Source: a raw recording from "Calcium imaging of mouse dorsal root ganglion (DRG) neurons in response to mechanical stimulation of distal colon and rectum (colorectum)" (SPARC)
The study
The authors record DRG sensory neurons that serve the distal colon and rectum (colorectum), to characterise their sensitivity to chemical stimuli and map where they lie. Ganglia stay connected to the colorectum ex vivo in 32–34°C Krebs solution. Mechanical stimuli (distension, mucosal shearing at 20-30 ml/min) precede the chemicals.

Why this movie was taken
It is one of many routine recordings across mice, ganglia and stimuli, not chosen for what it shows. It is the L5 DRG of a female mouse, 18.2 weeks, saline group. The file name indicates mucosal shear (fluid flow along the colorectal lining); onset times are not recorded. VGLUT2 sensory neurons express GCaMP6f (brighter when calcium rises); only a small share of a ganglion's neurons serve the colon. Top: widefield fluorescence, reduced in size. Bottom: same field, aligned, each spot's rise over its baseline relative to its surroundings (black none, white 4%), lightly smoothed. It hides field-wide changes; focus shifts, movement, debris or dust on the optics can light it up. 175 frames, about 35 s (timed from this mouse's other recordings), one in 12 of 2100 kept, so brief events can be missed. Scale not recorded.

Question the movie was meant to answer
Do any neurons in this ganglion change their calcium signal during mucosal shear, and if so which, where and when?

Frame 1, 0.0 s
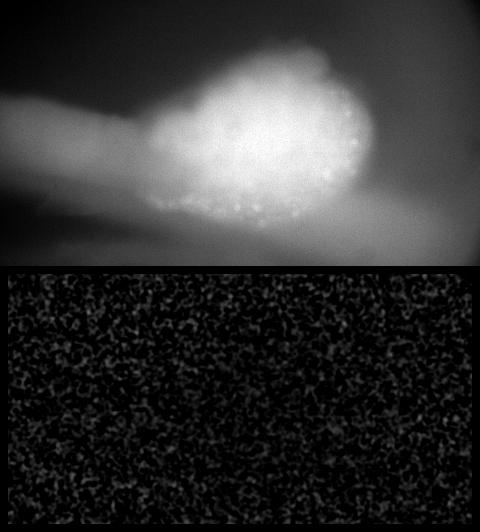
The L5 dorsal root ganglion holds the cell bodies of sensory neurons, each sending one axon branch to the periphery and another to the spinal cord. The pale trunk leaving one end of the bulging ganglion, and the dimmer band at its other side, are probably the nerve and root carrying those axons, though the frame does not say which is which. Colorectal afferents end in the gut wall. In such endings, shear is thought to open mechanosensitive channels and trigger spikes that travel to the ganglion; spikes invading the soma open voltage-gated calcium channels, and GCaMP6f brightens as it binds the calcium. Mucosal flow therefore tests which somata receive that traffic. Few should: in an earlier survey with this kind of preparation, only 7 of 791 colorectal afferents lay in L5, and all seven answered strong distension rather than shear (PMC6513768).

At this moment nearly all the neurons appear at rest. Individual somata stand out as bright spots only along two margins of the ganglion, where they lie in focus; the centre is a glow of overlapping, out-of-focus cells, so a responder there could be hard to resolve. Resting brightness reflects indicator level as well as calcium, so these spots need not be active. The change map is mostly fine noise, weaker over the bright ganglion than over the bath. One soma-sized spot beside the in-focus somata opposite the trunk stands just above that noise, and a single frame cannot say whether it is calcium.

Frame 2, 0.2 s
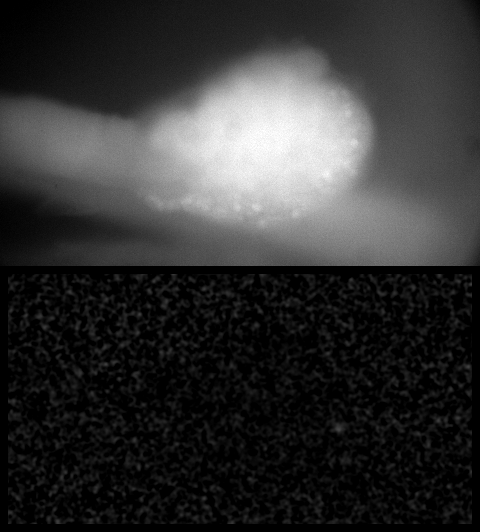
One neuron near the margin opposite the pale trunk, beside the row of in-focus somata, probably has raised cytosolic calcium. Its local GCaMP6f signal is about 1 to 1.5% above its surroundings at 0.2 s, in a compact patch the size of a cell body, and it exceeds anything seen at other places in the ganglion in this frame. The same spot was already slightly raised at 0.0 s, so the rise may have begun before the recording did. A few spikes invading the soma and opening its voltage-gated channels would do this. The tissue has not shifted measurably between the two frames, so movement is a poor explanation. Because the onset is not captured, the rise cannot be tied to flow.

The other resolved somata, including those along the second in-focus margin, show no clear rise. The finer, dimmer grain across the whole map, on and off the tissue, is measurement noise rather than neurons quietening.

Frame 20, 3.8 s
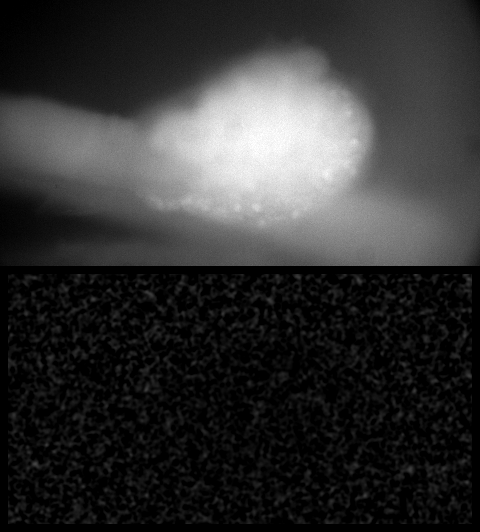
Two neurons carry brief calcium rises early in this interval, then the ganglion falls quiet. The one near the far margin stays about 1% above its surroundings until 0.8 s, fades at 1.0 s and is back at baseline by 1.2 s. That plateau and quick fall suit a short burst of spikes, with calcium then pumped out or buffered. The tissue holds still throughout, so a focus or position shift is unlikely. In a distension recording from this ganglion at the same focus, the same spot also rises for about three seconds, which supports a real, recurrently active cell.

As that cell fades, a second and weaker rise appears inside the ganglion toward the pale trunk. It builds from 1.2 s, peaks at 2.0 s at roughly 0.6%, and is gone by 2.4 s. It looks broad and blurred, as an out-of-focus soma would. In this ganglion's recordings at the other focus setting, a sharply focused cell at this very place flashes by more than 10% in repeated bouts lasting seconds, under both shear and distension. The faint patch here is probably that neuron seen out of focus.

Both rises are therefore likely calcium, but neither can be called a shear response. Flow onset is unrecorded, and both cells are also active without shear. The other resolved somata stay flat.

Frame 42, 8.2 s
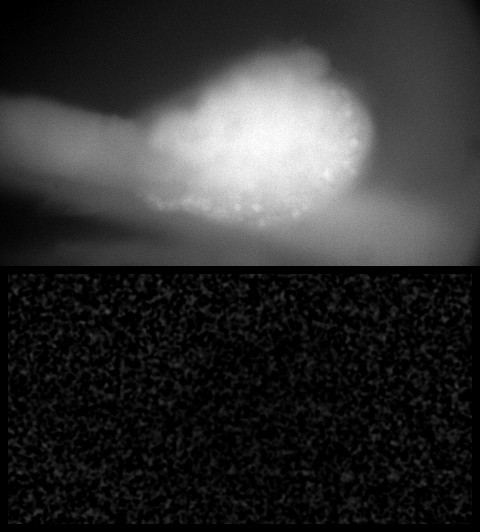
Most of the ganglion stays quiet from 3.8 to 8.2 s, and the two neurons that brightened earlier remain at rest, as do the other resolved neurons along both margins. A third place may be changing. Inside the ganglion, on the side away from the trunk and set back from the in-focus row, the local signal creeps up from about 5 s and is still slightly raised at 8.2 s. The lift is only about 0.3% and would not be noticed in any one frame. If it is calcium, sparse spikes arriving faster than the soma clears them would build it up this slowly; a slow drift in local brightness could look the same.

Elsewhere, the silence argues against strong, sustained firing in the in-focus cells, since a spike train should build GCaMP6f over several frames. It says less about sparse firing: one or two spikes may raise somatic calcium only slightly, and in the crowded centre, glow from overlapping cells would dilute even a larger rise. Flow may not have started, or the few colon-serving neurons here may be insensitive to shear or out of focus.

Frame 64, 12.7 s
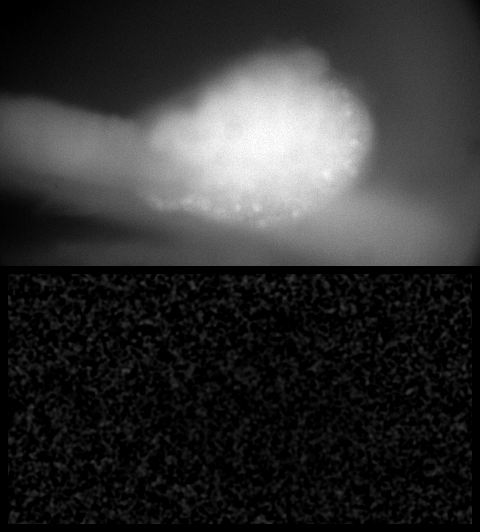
A third neuron now shows the clearest calcium rise of this interval. It lies inside the ganglion, on the side away from the trunk and set back from the in-focus margin, where a very slight lift was already under way. The rise steepens at 9.9 s, holds to 10.1 s, dips near 10.5 s, peaks again at 10.9 s and is back to baseline by 12.3 s. At its height the compact, soma-sized patch is about 1% above its surroundings. A slow build-up with two peaks about a second apart fits calcium summing over irregular spikes, with two short bursts on top. The tissue is not shifting here, and no comparable patch appears elsewhere, so movement explains it poorly. The cell sits among blurred neighbours, so the true change inside it is probably larger.

The resolved neurons along both margins hold their resting signal, and the two cells active earlier stay quiet. Whether flow drives this third neuron is unknown. Shear could have begun during the slow rise, but spontaneous firing would look the same: in other work about 8 to 10% of lumbar sensory neurons in control mice were scored as spontaneously active (PMC11017743).

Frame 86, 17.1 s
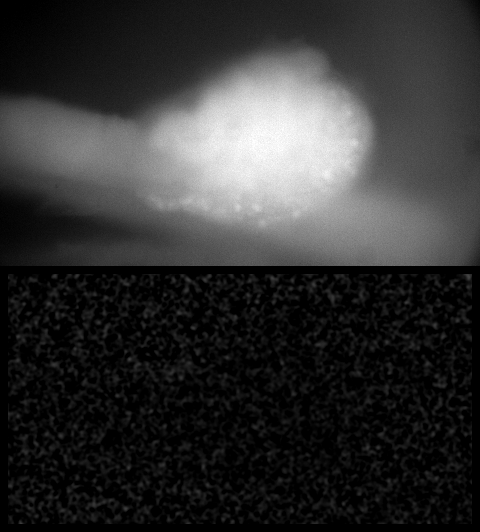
The ganglion falls quiet again from 12.7 to 17.1 s. No soma gains calcium and holds it, the three neurons that brightened earlier stay near rest, and the in-focus neurons along both margins keep their resting GCaMP6f signal. At 17.1 s the change map is very slightly brighter in a diffuse area at the ganglion's shoulder, where it narrows toward the pale trunk. This is barely above the surrounding grain, has no cell-body outline and appears only in this last frame, so it is not yet a response. If it is calcium in a buried soma, scatter through overlying tissue would blur it like this, and it should strengthen or persist; slight tissue movement at that sloping edge could look the same.

Nearly half the recording has now passed with three small, brief rises in three different cells and no sustained one. If flow has been on all along, it is not holding any visible neuron in steady firing. If it has not started, those rises were ongoing activity.

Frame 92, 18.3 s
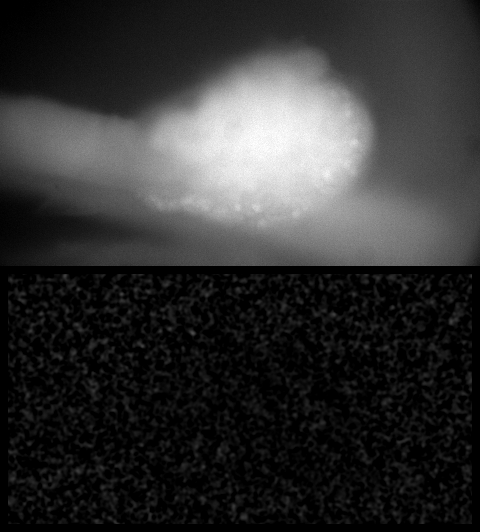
The ganglion stays at rest from 17.1 to 18.3 s, and the diffuse brightening at its shoulder near the pale trunk does not hold up. It is gone by 17.3 s and does not return. A GCaMP6f transient usually takes several tenths of a second to fade, so a real calcium rise in a buried soma should have lingered into that next frame. The earlier hint is therefore better read as noise or a brief tissue shift than as a neuron responding to shear.

No other soma takes over: the in-focus neurons along both margins keep their resting signal. The brightest fleck at 18.3 s lies over the bath just outside the ganglion, where there are no cell bodies, and shows how large chance fluctuations can be. Whether flow is on remains unknown, so this silence cannot yet be called insensitivity to shear.

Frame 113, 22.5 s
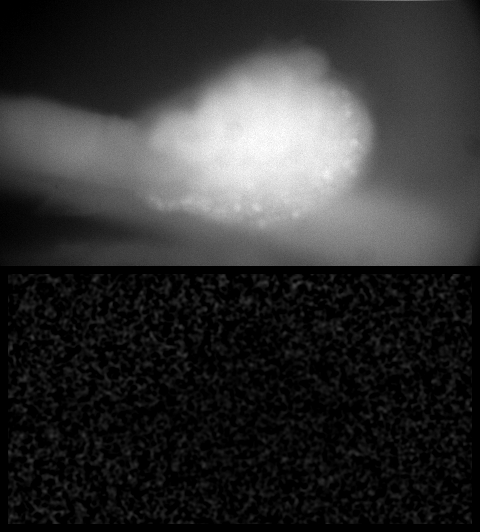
The ganglion stays at rest from 18.3 to 22.5 s. No soma gains calcium and holds it, and the in-focus neurons along both margins keep their resting GCaMP6f signal. The three neurons that brightened in the first 12 s have not become active again. The fleck over the bath at 18.3 s is gone by 18.9 s, as expected of noise.

The noise is weaker over the bright ganglion than over the bath, probably because more light gives a steadier relative measurement. A local rise near 1% was detectable in single cells earlier, so sustained firing in the resolved cells should show and is unlikely here. The limit is in the centre, where a responding neuron would add only a small fraction to the glow of its neighbours.

Almost two thirds of the recording has passed. The quiet could mean that flow has not started, that it started earlier and any response was brief, or that any shear-sensitive colon afferents here lie too deep to detect.

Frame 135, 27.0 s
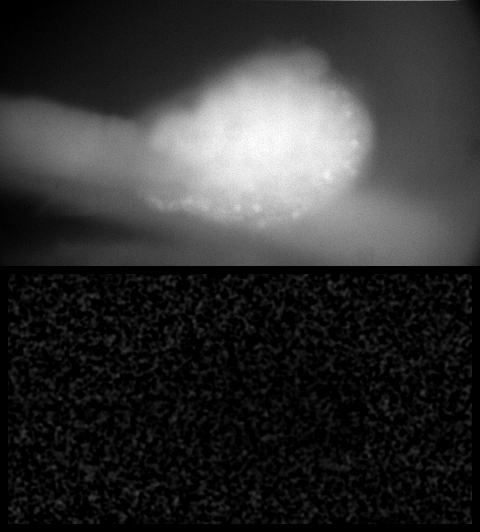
The ganglion's neurons stay at rest from 22.5 to 27.0 s, while the tissue itself begins to shift slightly from about 26 s. No soma gains calcium and holds it, and the in-focus neurons along both margins keep their resting GCaMP6f signal. Two very faint smudges, one curving along the far margin at 25.5 s and one near the ganglion's edge at 27.0 s, barely exceed the grain. The first is gone by 26.1 s. Both follow the edge of the tissue, where a small movement changes brightness most, so neither counts as a neuron responding. Flow could jostle the preparation in this way, but slow settling could too.

About three quarters of the recording has now passed with no rise since 12.3 s. In L6, nearly half of the colorectal afferents in an earlier survey answered shear, but L5 contributed under 1% of the total and none of its seven did (PMC6513768). Having no responder among the resolved somata would therefore be unsurprising even with flow on. The result describes these visible cells, not the whole L5 population.

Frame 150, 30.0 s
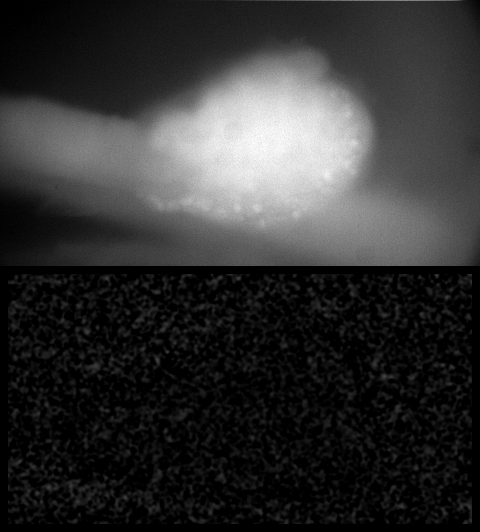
The neurons stay at rest from 27.0 to 30.0 s, but the preparation or its lighting changes. No soma gains calcium and holds it, and the in-focus neurons along both margins keep their signal relative to their neighbours. The smudge near the edge at 27.0 s is gone by 27.4 s, so it was not the start of a transient. The slight tissue shift that began near 26 s has grown and then levelled off.

In the last half second, ganglion, trunk, root and bath all dim together by 1 to 3%. A fall shared with the cell-free bath is not calcium leaving neurons; it points to the light source or focus. At 30.0 s the change map lifts very slightly in broad, ragged areas beside and below the trunk, with a hair-thin streak where the trunk meets the ganglion's shoulder. These have no cell-body shape, lie largely off the cell-rich tissue and arrive with the dimming, so altered light or movement explains them better than calcium in neurons or spikes in the trunk's axons.

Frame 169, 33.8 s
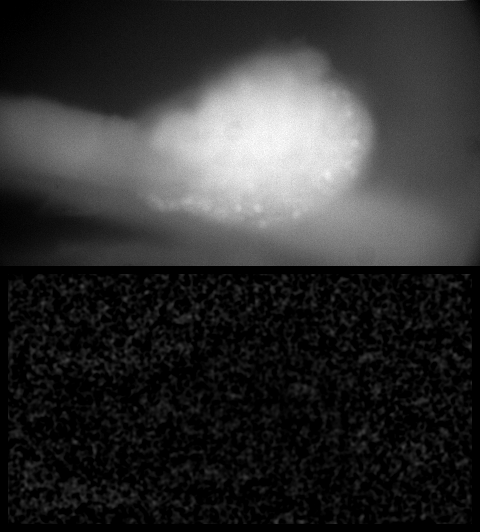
No neuron shows a secure calcium rise from 30.0 to 33.8 s, though two places come close while the tissue slides further. The neuron near the far margin that was bright at the start lifts again from about 32.6 s, peaks near 33.4 s at roughly 0.4% and is already declining by 33.8 s. Its return in the same spot makes a second, weaker transient possible. A faint patch deep in the ganglion, set in from the far margin, rises from about 31 s, peaks near 32.2 s and flickers on to 33.8 s. Both are no stronger than the largest changes elsewhere in the drifting tissue, so neither is a response.

The weak lift below the pale trunk recurs throughout, and another appears along the trunk's upper border by 33.2 s. Brightening also gathers along the rim at the far margin. These follow tissue edges rather than cell bodies, and they accompany a growing sideways shift, so drift explains them better than axonal spikes. Whether flow causes the drift is unknown.

The other resolved somata keep their resting signal. If flow is on, they are probably not strongly driven by it; sparse firing or buried responders could still be missed.

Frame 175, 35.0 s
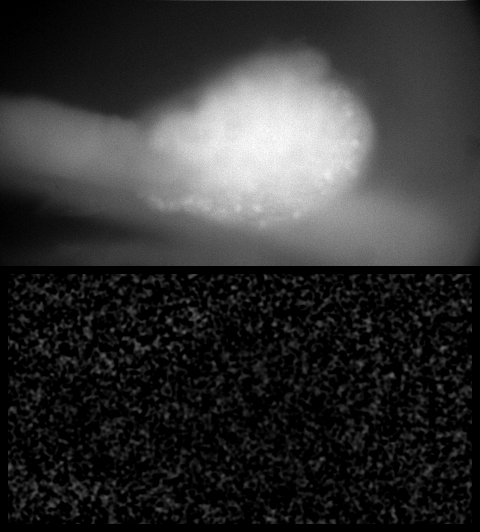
The ganglion ends the recording with no soma in this last 1.2 s gaining calcium clearly above the noise. The weak patch deep in the ganglion fades, and the neuron near the far margin returns toward baseline. A ragged lift runs along the rim at that margin, strongest from 34.2 to 34.8 s. It continues a slow brightening that began earlier with the tissue shift, follows the edge and has no cell outline, so drift is the likelier cause. The coarser grain at 35.0 s appears over ganglion and bath alike, so it is noise, probably from less smoothing at the end of the file.

Across the sampled frames, three neurons show small, brief rises that are probably calcium: one near the far margin from 0.0 to 1.0 s, one toward the trunk from 1.2 to 2.2 s, and one inside the ganglion peaking at 9.9 and 10.9 s. None is sustained and none can be tied to shear. Two of these cells also become active in recordings of the same ganglion under distension, which fits ongoing activity better than a shear-specific response. Because onset is unrecorded, brief events fall between sampled frames and the centre is blurred, this does not show that the L5 colon afferents are insensitive to shear.

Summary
The L5 ganglion houses sensory cell bodies whose peripheral axons serve several targets, only a few of them in the colorectum. Shear is thought to open mechanosensitive channels in gut endings; the resulting spikes can invade the soma, open voltage-gated calcium channels and brighten GCaMP6f. Most somata resolved along two margins keep their resting signal from 0 to 35.0 s, while the centre remains an overlapping glow. Three cells probably show small calcium rises, each about 1% or less of the local light. One near the far margin is raised from the first frames to 1.0 s. One toward the trunk, blurred, rises from 1.2 to 2.2 s. A third, inside the ganglion, creeps up from about 5 s, peaks at 9.9 and 10.9 s and is back by 12.3 s. From then to about 26 s the neurons are quiet. The tissue then shifts slightly, the whole field dims between 29.4 and 30.0 s, and broad lifts appear beside the trunk and along the rim, which fit drift or changing light better than calcium. The system looks sparsely active, not demonstrably driven by shear.

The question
Three neurons probably change their calcium signal, but none can be called a shear responder. The rises are compact, occur while the tissue is still, and exceed those at hundreds of other places in the ganglion. The far-margin and trunk-side cells are also active in a distension recording at the same focus, and the trunk-side cell fires in repeated bouts at the other focus setting under both stimuli. That argues against shear-specific drive. For the other in-focus somata, strong sustained firing is unlikely. In an earlier survey only 7 of 791 colorectal afferents were in L5, all responding to strong distension and none to shear (PMC6513768), so a null result is expected. The movie cannot settle the matter, because flow onset is unrecorded, brief transients may fall between sampled frames, buried neurons are blurred, and the map hides field-wide changes.

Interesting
1. The trunk-side neuron is barely visible here, yet at the other focus setting it flashes by more than 10% in bouts lasting seconds. It may be spontaneously active, or serve a target other than the colon. I am confident that it is active and unsure why; mucosal afferents are usually silent at rest (PMC6288476). Cutting or blocking its nerve, and recordings with no stimulus, would separate these.

2. The third neuron's calcium climbs slowly over about five seconds before two peaks a second apart. Irregular spikes summing in the soma could do this. I have moderate confidence in the rise at 9.9–10.9 s and little in the slow ramp, and this cell showed no clear repeat elsewhere. All 2100 frames of its trace, with repeated timed shear, would test it.

3. The far-margin neuron is active at the start and may lift weakly again near 33.4 s, during tissue drift. I trust the first and not the second. Motion-corrected single-soma traces and a calcium-insensitive reference dye would decide.

